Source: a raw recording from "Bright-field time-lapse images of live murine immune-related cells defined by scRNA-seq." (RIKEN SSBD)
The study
The depositors filmed single live mouse cells in bright field, then isolated each with an automated cell picker and profiled it by single-cell RNA sequencing, which gave its type. One set covers three cell lines (T cell, leukemia, hematopoietic progenitor), the other primary blood mononuclear cells (CD4+ T, CD8+ T and B).

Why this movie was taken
It is one of many recordings that pair a cell's appearance over time with its sequencing-defined type. This cell was assigned to the T cell line; the three lines were apparently imaged as a mixture (inferred from the file name). No treatment, stimulus or control is recorded; medium, temperature and substrate are unknown. Greyscale transmitted light, Nikon Ti2-E, 20x objective, one focal plane, no fluorescent marker; brightness is optical contrast and depends on focus. 30 frames, 1 min apart, 0 to 29 min. The field is a 32 x 32 µm crop, enlarged 4x (bicubic) from 100 x 100 pixels, so 0.08 µm per pixel as shown but real sampling is 0.32 µm. Contrast is fixed; no frames were dropped or averaged. The crop appears re-centred on the cell in each frame (inferred), so travel across the dish cannot be read.

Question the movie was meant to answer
What do the outline, size and internal bright-field texture of this cell look like over 29 min, and do they change?

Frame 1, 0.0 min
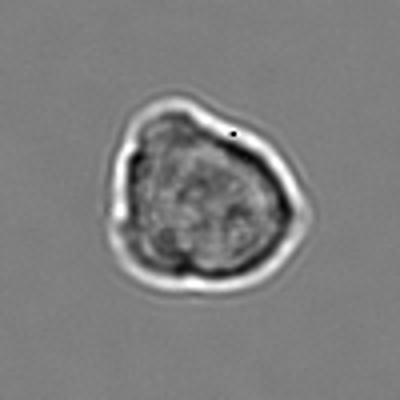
This is a single living mouse cell, later assigned by its transcriptome to a T cell line. At about 13-15 µm across it is roughly twice the width typical of a resting primary mouse T cell, which fits a line kept growing and dividing. In such lymphoid cells a large nucleus usually fills most of the volume, within a thin layer of cytoplasm holding mitochondria, vesicles and other organelles. Beneath the membrane, a cortex of actin and myosin sets the shape: contraction rounds the cell, while local actin growth or weakening of the cortex lets the surface push out. With no stimulus recorded, the movie tests how much this surface and interior rearrange on their own over 29 minutes.

The cell now looks intact but is not at rest as a sphere. Its outline is a rounded triangle, with a broad lobe at one corner, a blunter point at another, and a notch beside a smaller bulge at its base, so cortical tension is probably uneven. The lobes could be blebs or actin-driven protrusions; one frame cannot decide. The sharp, continuous edge and finely mottled interior argue against lysis. Without a label, the mottling mixes nuclear and cytoplasmic structure, and I cannot trace a nuclear border with confidence.

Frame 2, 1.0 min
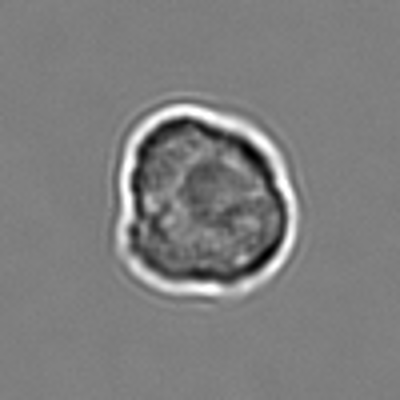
Within one minute the cell has drawn in its corners and become more compact, so its cortex is being actively remodelled. The blunt point has been pulled back into a smooth curve, narrowing the cell by 1-2 µm, and the broad lobe opposite is shorter, with a crisper, darker edge. The deep notch at the base has relaxed to a shallow dent, while a small bulge remains at the neighbouring corner. Actomyosin contraction under the protruding membrane would probably do this. In other cells, blebs expand for about 10-30 s and are retracted over 1-2 min [PMC4632591], but small actin protrusions can retract as fast, so the choice between them stays open.

The smaller outline, about 3-4% less in area, need not mean lost volume: the cell may simply have become taller, and a focus shift could sharpen the rim. The interior has rearranged too, with a smoother, darker patch now near the centre, perhaps part of the nucleus, though its border is not traceable.

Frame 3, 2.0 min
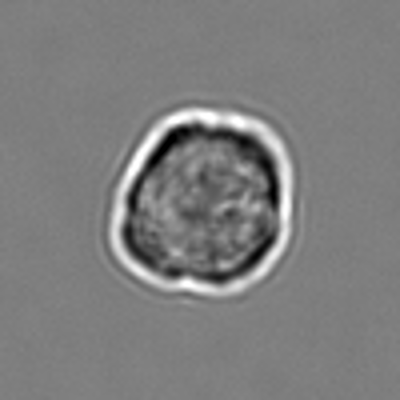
The cell has almost stopped becoming more compact, losing only about 2-3% more of its projected area, and is now mainly redistributing its shape: one part of the surface draws in while others fill out, with little change in width. The remaining broad lobe has flattened into a nearly straight flank, while the next shoulder and the corner that carried the small bulge have each rounded outward by a little under 1 µm. A sharper notch has formed in the base, to one side of the earlier dent. Local cortical contraction, pushing cytoplasm toward less tense regions, could produce this exchange. A partial roll of a loosely attached cell could also move lobes and notches around the outline, and one-minute sampling cannot separate the two.

The smooth central patch has given way to finer mottling, with a new bright-and-dark cluster off-centre. That weakens my suggestion that the patch was nuclear: organelle movement, rolling or a small focus change could each explain its loss. The edge remains continuous, with no sign of lysis.

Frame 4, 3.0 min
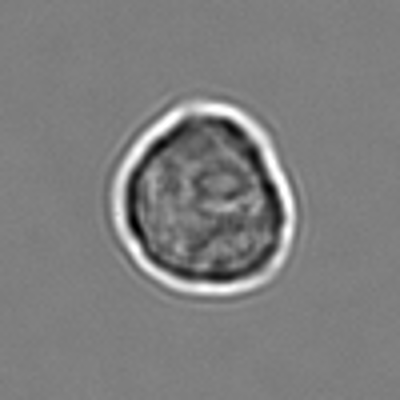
The cell keeps exchanging shape around its edge, now gathering into a blunt lobe at the top while the flank beside it draws in. The shoulder that had filled out a minute ago has retracted by about 1-1.5 µm into a slightly concave flank, the opposite flank has rounded outward, and the base notch has smoothed away. Width barely changes, so cytoplasm was probably pushed from a locally contracting cortex toward softer regions. The smooth, evenly grey area under the lobe could be organelle-poor cytoplasm, as occurs in both blebs and actin-rich protrusions.

A bright band persists close to where the bright-and-dark cluster lay. If it is the same structure, it argues against a large in-plane turn, though tilting remains possible. Beside it an oval, dark-rimmed feature about 3-4 µm long has come into view. It could be a nuclear fold, a nucleolus or a vacuole, and may simply have moved into focus.

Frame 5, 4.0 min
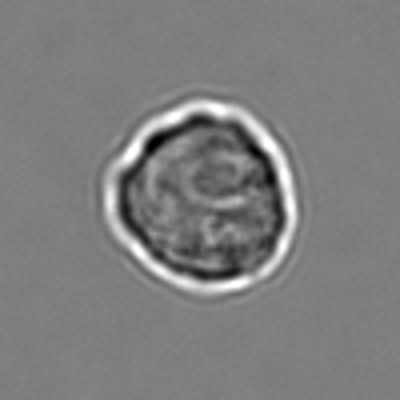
The cell has pushed out a new low shoulder on the flank opposite the recent concavity, and that concavity has largely filled in, so the sites of protrusion keep changing within a minute. The shoulder stands out by just under 1 µm, leaving a shallow notch between it and the upper lobe, which has become slightly wavy. The bordering flank has hardly moved inward, so the notch probably reflects membrane advancing beside a more firmly held stretch of cortex. A small bleb or actin-driven bulge would each fit. Overall size is little changed.

The oval feature and the bright band beside it have stayed in nearly the same place, which supports my view that the cell is not turning much in plane and makes rolling a weaker explanation for this shape change. The oval's contrast has reversed, from paler centre and dark rim to darker centre and pale rim. A slight change in its height relative to focus would do this, so its composition need not have altered. Nucleolus, nuclear fold and vacuole all remain possible.

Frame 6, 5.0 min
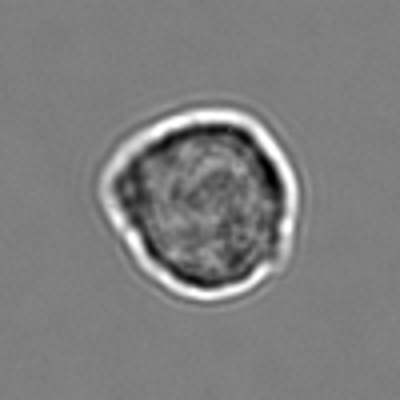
The cell has absorbed its newest shoulder into a blunt corner and begun pushing out a second small bulge on the opposite, lower side. The notch above the shoulder filled by roughly 0.7 µm and the wavy upper lobe flattened, while the flank below the corner straightened slightly inward. Overall size is almost unchanged, consistent with cytoplasm shifting between regions of uneven cortical tension.

The new lower bulge is about 2 µm long, with a much fainter edge that meets the neighbouring cortex at a sharp step. It is probably thinner than the main body or at a different height. A young bleb or a thin actin-rich ruffle would fit. The first corner now encloses small bright and dark grains, so it probably holds organelles or vesicles rather than only clear cytoplasm.

The oval has lost its sharp rim and bright band, but a diffuse darker patch lies within about 0.5 µm of its former place. It may be the same body out of focus, so its blurring alone does not show rolling. The finer texture around it has rearranged too, and tilting or internal movement cannot be excluded.

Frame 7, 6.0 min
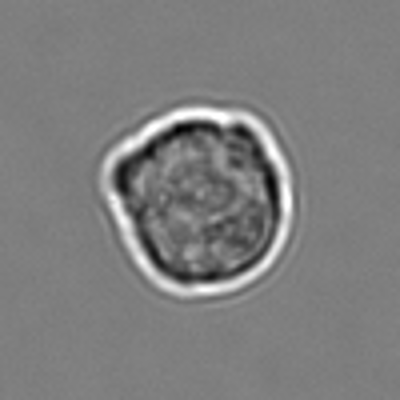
The cell has taken back its faint lower bulge and put out a new one on the opposite, upper shoulder, so protrusions still appear and disappear within a minute or two. Where the bulge and its sharp step were, the edge is now a smooth, evenly dark-rimmed curve. The new bulge spans about 3-4 µm but rises well under 1 µm, with a notch where it meets the upper edge. Its rounded profile and narrow notch lean slightly toward a bleb, but a small actin-driven ruffle remains possible. The dark bars inside could be organelles or folds of overlapping membrane.

The older side corner has instead persisted and become a more distinct lobe, mainly because the flank below it drew in by about 0.5 µm while its tip and the flank above hardly moved. Pinching beside a standing lobe, rather than further protrusion, thus sharpened it. Its grains have given way to a smoother pale patch, so its contents probably move, or sit at a changed height. The central texture has rearranged again without a traceable nuclear border, and overall size has barely changed.

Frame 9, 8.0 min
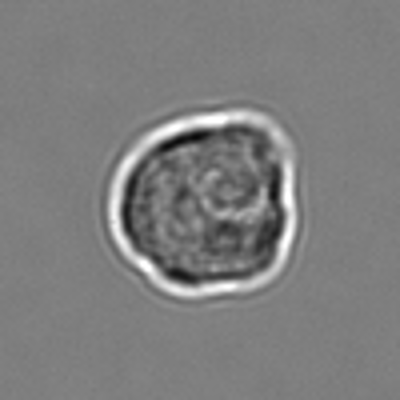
The cell has absorbed its longest-lasting lobe and moved its shape changes to the opposite flank. The side lobe, present as a shoulder or corner since 4 min, had mostly merged into a broad shoulder by 7 min and is now part of a smooth curve. Meanwhile the far flank pinched inward by roughly 0.5-1 µm, leaving a dark-lined bulge below; by 8 min that pinch had opened into a shallow dent as the upper corner pushed out. This exchange again fits local cortical contraction driving cytoplasm toward softer regions. The new corner's faint edge suggests membrane that is thin or out of focus, so bleb and actin ruffle remain equally possible. A fresh notch has formed near the base.

Inside, a pale arc about 5 µm across, hinted at by 7 min, now partly encircles a greyer region beside the active flank. It could be a nuclear fold, a vacuole edge or clustered organelles; its link to the earlier oval is uncertain. Overall size is little changed, and the edge stays continuous.

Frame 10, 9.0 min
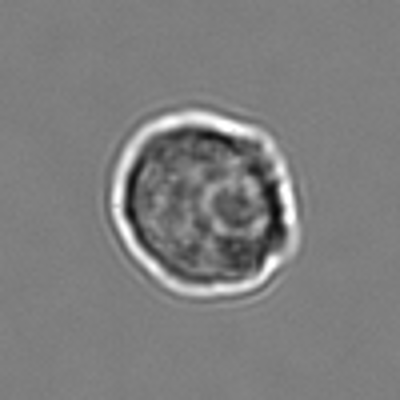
The cell has pulled in its upper corner by about 1.5 µm and shifted the activity down the same flank, pushing out a small, faint-edged bulge near the bottom of it. The cortex just below the bulge drew in, leaving a sharp step, while the opposite upper shoulder filled out and the base notch smoothed away. Local contraction displacing cytoplasm would explain this exchange. The fainter edge again suggests thin or out-of-focus membrane, which does not separate a bleb from an actin ruffle. Activity has stayed on this flank since 7 min, a possible temporary polarity, though too brief to be sure.

The pale arc now forms a nearly closed ring, about 5 µm across, around a darker centre, shifted roughly 1.5 µm down the flank. Its persistence makes a chance alignment of grains less likely; a vacuole, nuclear fold or large nucleolus all remain possible. A slight turn of the cell could contribute, but the darker patch below the ring did not follow a simple rotation.

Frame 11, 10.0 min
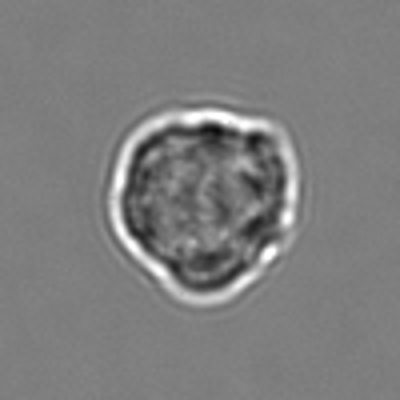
The cell has begun pulling back its faint lower-flank bulge while pushing out a blunt lobe at the base and refilling the upper corner it withdrew a minute ago. The base lobe advanced by almost 1 µm and the corner by about 1 µm, as the cortex between the base and the shrinking bulge drew inward and flattened. Contraction there probably drove cytoplasm into softer neighbouring regions, though actin growth could also have extended the lobe. A short, faint stretch of edge remains at the old bulge, so its withdrawal is incomplete or its membrane is thin or out of focus. With the base now active too, the temporary polarity I suggested looks less likely.

The nearly closed ring has broken up, leaving at most a weak pale arc nearer the centre, while dark bars have appeared beside the flank. Tilting or a focus change could hide an intact vacuole or nucleolus, but a shifting nuclear fold or regrouped organelles would also fit. The ring was not a dependable landmark.

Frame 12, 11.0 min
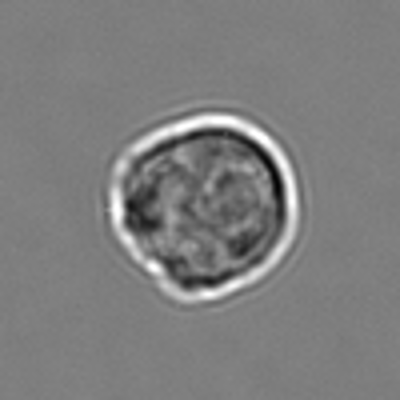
The cell has smoothed the flank that was most active since 7 min and now has its irregular surface on the opposite side. The upper corner there drew in by almost 1 µm, and the faint bulge and its step merged into one even, dark-rimmed curve, so cortical tension has probably become more uniform along that flank. Across the cell, the upper shoulder flattened inward by roughly 0.6 µm, leaving a blunt, faint-edged corner. The base lobe lost some height and leaned toward that side, bordered by a new notch. No region filled out to match these withdrawals, and the projected area fell by about 6%, so sideways displacement of cytoplasm is not enough: the cell probably became taller as it contracted, though a small focus change could add to this.

A partial pale ring, again about 5 µm across, has reappeared beside the smoothed flank, within about 0.5 µm of where it lay at 9 min. One structure passing in and out of focus is now likelier than chance, although regrouped organelles could look similar. Dark clumps beneath the irregular flank may be gathered organelles or folded membrane.

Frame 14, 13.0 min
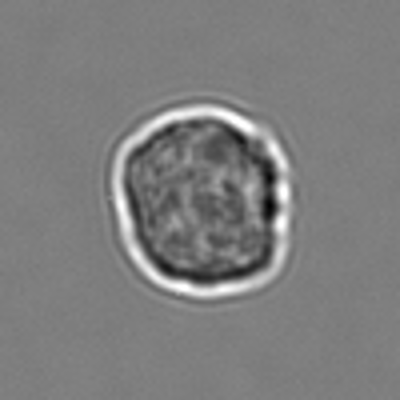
The cell has again moved its irregular surface to the opposite flank, so the even cortical tension I suggested at 11 min lasted only briefly. By 12 min the formerly notched lower flank had filled out by about 0.8 µm, while the blunt corner above it became a distinct lobe about 3 µm wide, dark and pinched at its neck. The lobe arose mostly by pinching: the flank just below drew in by 0.7-0.8 µm, but its tip advanced only 0.2-0.3 µm. A minute later it was a blunt corner again, because the cortex on both sides filled out by 0.3-0.5 µm while the tip withdrew by less than 0.5 µm. This suggests a cortical constriction that tightened and relaxed, and gives no particular support to a bleb.

The opposite flank, slightly dented at 12 min, is now beaded, with a small faint-edged bulge above it. A dark line continues beneath this bulge. It could be cortex left behind under lifted membrane, or simply overlapping folds.

Dark clumps now underlie this flank, as they did the other at 11 min, which favours folded surface over a fixed organelle cluster. The partial ring has faded into mottling, while overall size is little changed after a partial regain since 11 min.

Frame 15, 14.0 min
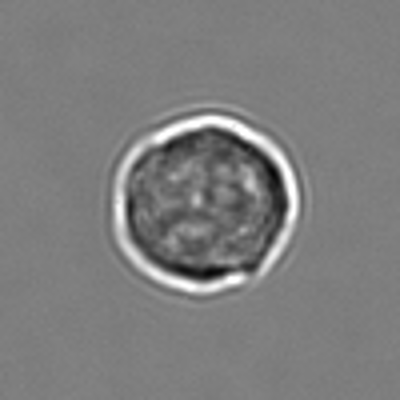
The cell has unfolded its beaded flank and become rounder, shortening by about 1 µm along its longer axis while widening by roughly 0.6 µm across. Its projected area fell by 5-7% at the same time, so more surface drew in than filled out; rounding up into a taller shape would do this without loss of volume, though focus could contribute. The beads and the faint-edged bulge above them have merged into one smooth, dark-rimmed curve that bows outward. The dark clumps beneath vanished with the beading, which supports folded or puckered surface rather than clustered organelles. If the bulge was a bleb, a new cortex may have assembled under its membrane, but simple unfolding or a change in height would look similar.

The irregularity has moved to the adjoining lower corner, where the flank has drawn in to a straight facet, ending in a sharp step at the base. Contraction there probably pushed some cytoplasm into the bowed flank. The facet's faint edge slightly overshoots the step, so the two stretches of membrane may lie at different heights.

Inside, small bright grains and a pale band have appeared amid the mottling, perhaps organelles moving into focus; no nuclear border is traceable.

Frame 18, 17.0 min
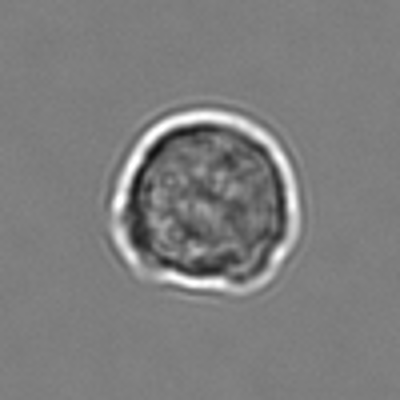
The cell keeps making short-lived protrusions, now at the two lower corners, while its upper cortex has smoothed into an even dome. By 15 min the base had pushed a faint-edged corner out past the step, but a minute later that whole side was a smooth curve, so the protrusion was absorbed or swept into the outline within about a minute. At 16 min the cell was at its roundest and smallest so far, with about 10% less projected area than at 13 min. By 17 min it had spread again by about 8%: the same region had put out a rounded bulge about 4-5 µm long, the opposite corner and the dome had pushed out, and the base between them had flattened. Probably the cortex contracted the cell into a rounder, taller shape and then yielded at softer sites, but a single plane cannot show the height, and focus may add to the change.

A dark and pale line runs beneath the new bulge, roughly continuing the main body's contour. Old cortex left under detached membrane would look like this, so this bulge leans toward a bleb, though an overlapping ruffle is still possible. Small rings inside may be vesicles.

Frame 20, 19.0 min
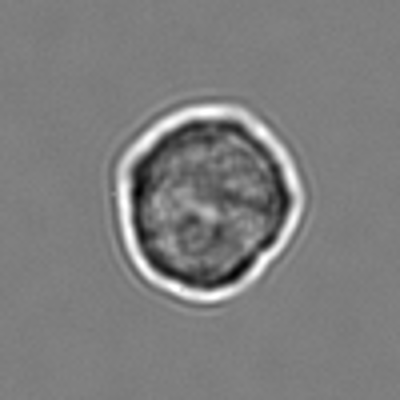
The cell has reabsorbed the lower-corner bulge within about two minutes and taken on a more polygonal outline. By 18 min the inner line had faded and the bulge had become a faint-edged point that had hardly withdrawn. A minute later that flank had drawn in by 0.5-1 µm and was nearly straight, with a dark rim and one small notch. A bleb that rebuilt its cortex and contracted would fit, but the pointed stage is less bleb-like, so a retracting ruffle remains possible. The opposite lower corner had already smoothed by 18 min. Meanwhile the mid-base rounded out by about 1 µm and new blunt corners formed on the upper and side flanks, probably as cytoplasm was displaced; the cell is a little under 1 µm longer on its vertical axis and no wider.

Inside, a round dark patch with a pale rim at 18 min gave way to a dark ring with a paler centre, about 3 µm across, in nearly the same place. A nucleolus or vacuole shifting through focus could do this. A dark streak toward the side corner may be a nuclear fold.

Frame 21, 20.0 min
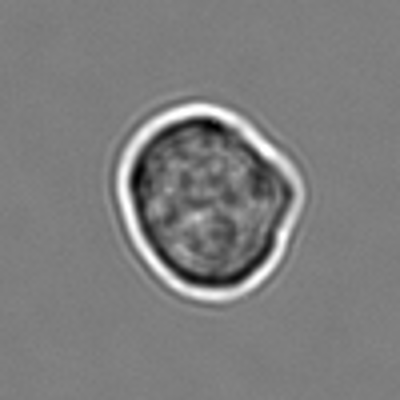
The cell has turned its side corner into a distinct lobe, less by pushing it outward than by pinching the cortex around it, and has probably also turned in plane. The upper flank drew in by about 0.8 µm to a shallow concavity, while the notch below now lies roughly 2 µm nearer the lobe, whose tip has hardly moved. Next to that notch the lower flank bulged out by about 0.6 µm as the far lower flank drew in and the opposite upper corner smoothed. Local contraction displacing cytoplasm still fits, and overall size is almost unchanged.

The notch, upper corner, internal dark streak and 3 µm ring have all shifted the same way around the cell, and the interior pattern matches its earlier state best after a turn of roughly 25-30°, though only modestly better than chance. The stationary lobe tip does not fit a rigid turn, so the surface there must also have been reshaped.

A dark clump and a fine pale line now lie inside the lobe, suggesting folded membrane or remaining cortex. If the clump is the former streak, a nuclear fold becomes less likely. The ring has become a rounded dark patch about where such a turn would carry it, so it may be the same body, perhaps a nucleolus or vacuole.

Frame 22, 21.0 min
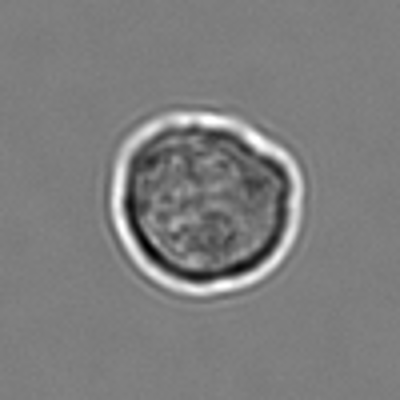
The cell has relaxed its pinched side lobe and become rounder, shortening by about 1 µm along its longer axis while widening by roughly 0.4 µm. The flank below the lobe filled outward by about 1 µm, leaving only a faint kink where the notch had been, while the base and top drew in. Easing of the local cortical pinch, with cytoplasm displaced from the shortening axis, would explain this. The refilled flank is underlain by smoother grey, probably organelle-poor cytoplasm.

The lobe tip, kink and upper concavity all lie slightly farther around in the same direction, but the dark clump and lower central patches have hardly followed. A whole-cell turn is therefore less convincing than surface reshaping. Because the clump persists as the lobe relaxes, organelles now seem as likely as folded membrane.

The upper cortex opposite has become faint-edged and angular, with a tiny notch at the top, so a new protrusion may be starting there.

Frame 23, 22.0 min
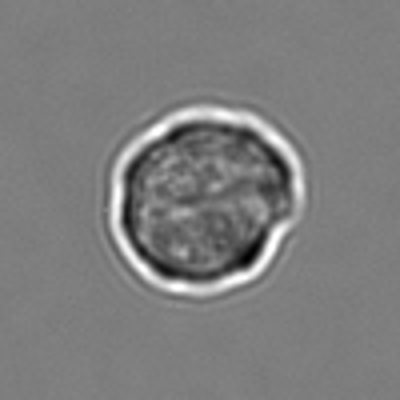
The cell has renewed the cortical pinch beside its side lobe, so the rounding at 21 min was only a pause. The flank below the lobe drew in by roughly 1 µm to a sharp notch, while the concavity above filled outward by about as much. Local contraction displacing cytoplasm still fits. The lobe is now a faint-edged bulge about 3-4 µm long, set farther toward the notch. A dark and pale boundary beneath it roughly continues the main body's contour, as old cortex under a bleb would, though an overlapping ruffle is possible. The dark clump has moved much less than the notch, which again favours reshaping over whole-cell turning.

The upper cortex suspected of starting a protrusion has formed only a low dome, with a flattened flank beside it.

A dark line about 5-6 µm long now crosses the interior, possibly a nuclear fold or a gap between organelle-rich regions. With a notch on one side only, it is not evidence of division.

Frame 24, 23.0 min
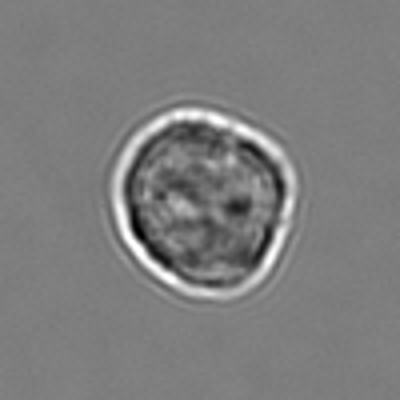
The cell has lost the bulge beside its pinch within a minute: the side drew in by about 0.7 µm and the sharp notch shrank to a faint kink. This speed, after the inner boundary seen at 22 min, fits a bleb whose cortex rebuilt and contracted, though a retracting ruffle, or a tilt that carried the bulge out of profile, remains possible.

The upper flank next to the former bulge and the opposite lower flank also pulled in by almost 1 µm and straightened, while the lower corner between the pinch and the base rounded outward by a little over 0.5 µm. Contraction of those flanks probably pushed cytoplasm into that corner, although the projected area also fell by about 6%. Pale and dark lines beneath the corner could be a new protrusion's inner boundary or folded membrane.

The interior seems to have turned in plane by about 24°, because its pattern matches the previous minute only after such a rotation. The outline did not turn with it, so the contents moved inside the cortex or the surface was reshaped at the same time. The long dark line is thus probably reoriented and partly lost from focus rather than gone, and with no furrow deepening there is still no sign of division. A compact dark spot, just under 2 µm across, now lies inward of the former lobe; it could be the old clump carried round and inward, or a nucleolus, organelle cluster or vacuole newly at this focus.

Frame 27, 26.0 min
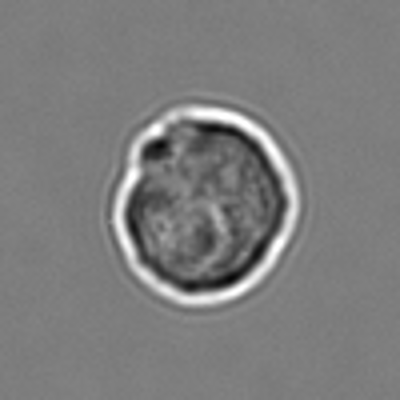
The cell has moved its active region to the upper cortex, ending with a pinched lobe on one upper shoulder. By 24 min the lower corner and its inner lines had merged into a smooth, dark-rimmed base, while one upper flank dented inward and the top and opposite shoulder pushed out with faint edges. The dent and a pointed top persisted at 25 min. Within the next minute the dented flank filled into a smooth curve and the opposite shoulder was pinched into a lobe about 4 µm wide between two shallow notches. Shifting cortical contraction and displaced cytoplasm still fit, and overall size is little changed.

A dark clump about 2 µm across fills the lobe. Its appearance with the pinch favours folded surface, though gathered organelles are possible; a bleb is not shown.

The compact spot from 23 min faded but held its place to 25 min, so it was probably one structure leaving focus. A pale arc now borders a greyer region, resembling the 8–11 min ring, but their identity cannot be established.

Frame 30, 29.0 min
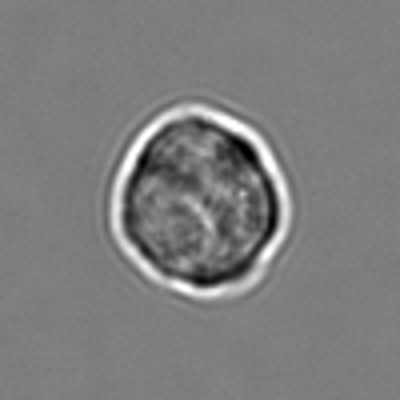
The cell undid its pinched shoulder lobe within a minute and kept moving its protrusions around the edge until the recording ended. By 27 min the lobe had merged into a straight flank and its dark clump had faded, leaving a weaker dark patch about 1.5 µm further in, so folded surface and gathered organelles both remain possible; a small faint bulge appeared across the top. A minute later that bulge had flattened, and faint-edged corners had pushed out at the top and low on the side. By 29 min the low corner was drawn in, the top had become a blunt apex, and a faint, stepped bulge had formed on the opposite side of the base. Bleb and ruffle remain unresolved here.

The pale arc stayed within about 1-1.5 µm, though weak at 27 min, as the rounded region beside it alternated paler and darker. One structure shifting through focus, perhaps a nuclear fold or vacuole, is now likelier than chance grains.

Over 29 minutes the outline never settled, yet projected area stayed within about 10% of its average, lowest when the cell was roundest at 14-16 min, and I saw no lasting polarity, division or lysis. This is probably spontaneous cortical remodelling in an intact cell, though its trigger is unknown.

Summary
Actin and myosin beneath the membrane normally set a lymphoid cell's shape. Contraction rounds or pinches it, while actin growth or cortical weakening lets the surface push out. This T-line cell started as a rounded triangle at 0 min and drew in its corners by 1 min, narrowing by 1-2 µm. Bulges and lobes of roughly 2-5 µm then appeared around the edge, most lasting only a minute or two, though one side lobe lasted from 4 to about 7 min. Activity stayed mainly on one flank from 7 to 9 min. The cell became roundest and smallest in outline at 14-16 min, then spread again at 17 min with bulges at the lower corners. It formed a pinched side lobe at 20-22 min, and activity reached the upper cortex and then the base at 24-29 min. One region often drew in as another filled out, so local contraction probably displaced cytoplasm, and several lobes (6, 12, 20 min) arose more by pinching beside them than by outward growth. The mottled interior kept rearranging and turned by about 24° at 22-23 min without the outline following. The edge stayed continuous, and I saw no division or lysis.

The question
The movie answers it partly. The outline clearly changes: triangular at 0 min, cornered at 5, compact with one irregular flank at 11, nearly round at 16, side-lobed at 20 and blunt-topped at 29. Apparent size changes modestly; the cell stays about 14-16 µm across including its bright rim, but its projected area dips by about 10% between 13 and 16 min and recovers about 8% at 17. Rounding into a taller shape could do this, but a single plane cannot show volume, and focus may contribute. The texture stays mottled, yet its pattern keeps little resemblance to itself beyond 2-3 min, and focus, tilt and real organelle movement cannot be separated. A nuclear border is never traceable. Three other T-line cells in the same dataset also reshape every minute, by 10-12% of their outline area against 7% here, while one rounded leukemia cell changes only 3%. Another leukemia cell is strongly elongated, so active reshaping is not special to the T cell line, and these few cells cannot define what is typical.

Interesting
1. Some bulges overlie an inner line continuing the cell body's contour (17, 22 min) and vanish within one to two minutes. These may be blebs that leave old cortex behind and then rebuild it; my confidence is moderate to low, as ruffles could look similar. In Arp3-depleted T cells, blebs of about 3 µm expand over 19 s and retract over 32 s [PMC7028084], too fast for one-minute sampling. Imaging membrane and F-actin every 1-2 s would test this: myosin II inhibition should suppress blebs, whereas Arp2/3 inhibition should remove ruffles but may add blebs.

2. A pale arc or ring about 5 µm across appears at 8-9 min and returns at 11 min within about 0.5 µm of its place; a rounded dark body about 3 µm across appears at 18-20 min, and a similar arc at 26-29 min. Each may be one structure crossing focus, such as a nuclear fold, nucleolus or vacuole. I am fairly confident of a real structure in each period, but not that they are the same. DNA, nucleolar and vacuole labels in z-stacks would identify it.

3. Dark clumps sometimes accompany puckered surface and fade when it smooths (13-14, 26-27 min). Folds may store spare membrane for protrusions, but over the whole movie dark patches beneath the edge do not track its roughness, and a smooth-edged leukemia cell has similar clumps. My confidence is therefore low for both folding and storage. A membrane dye in 3D, with mild osmotic swelling, could test both.

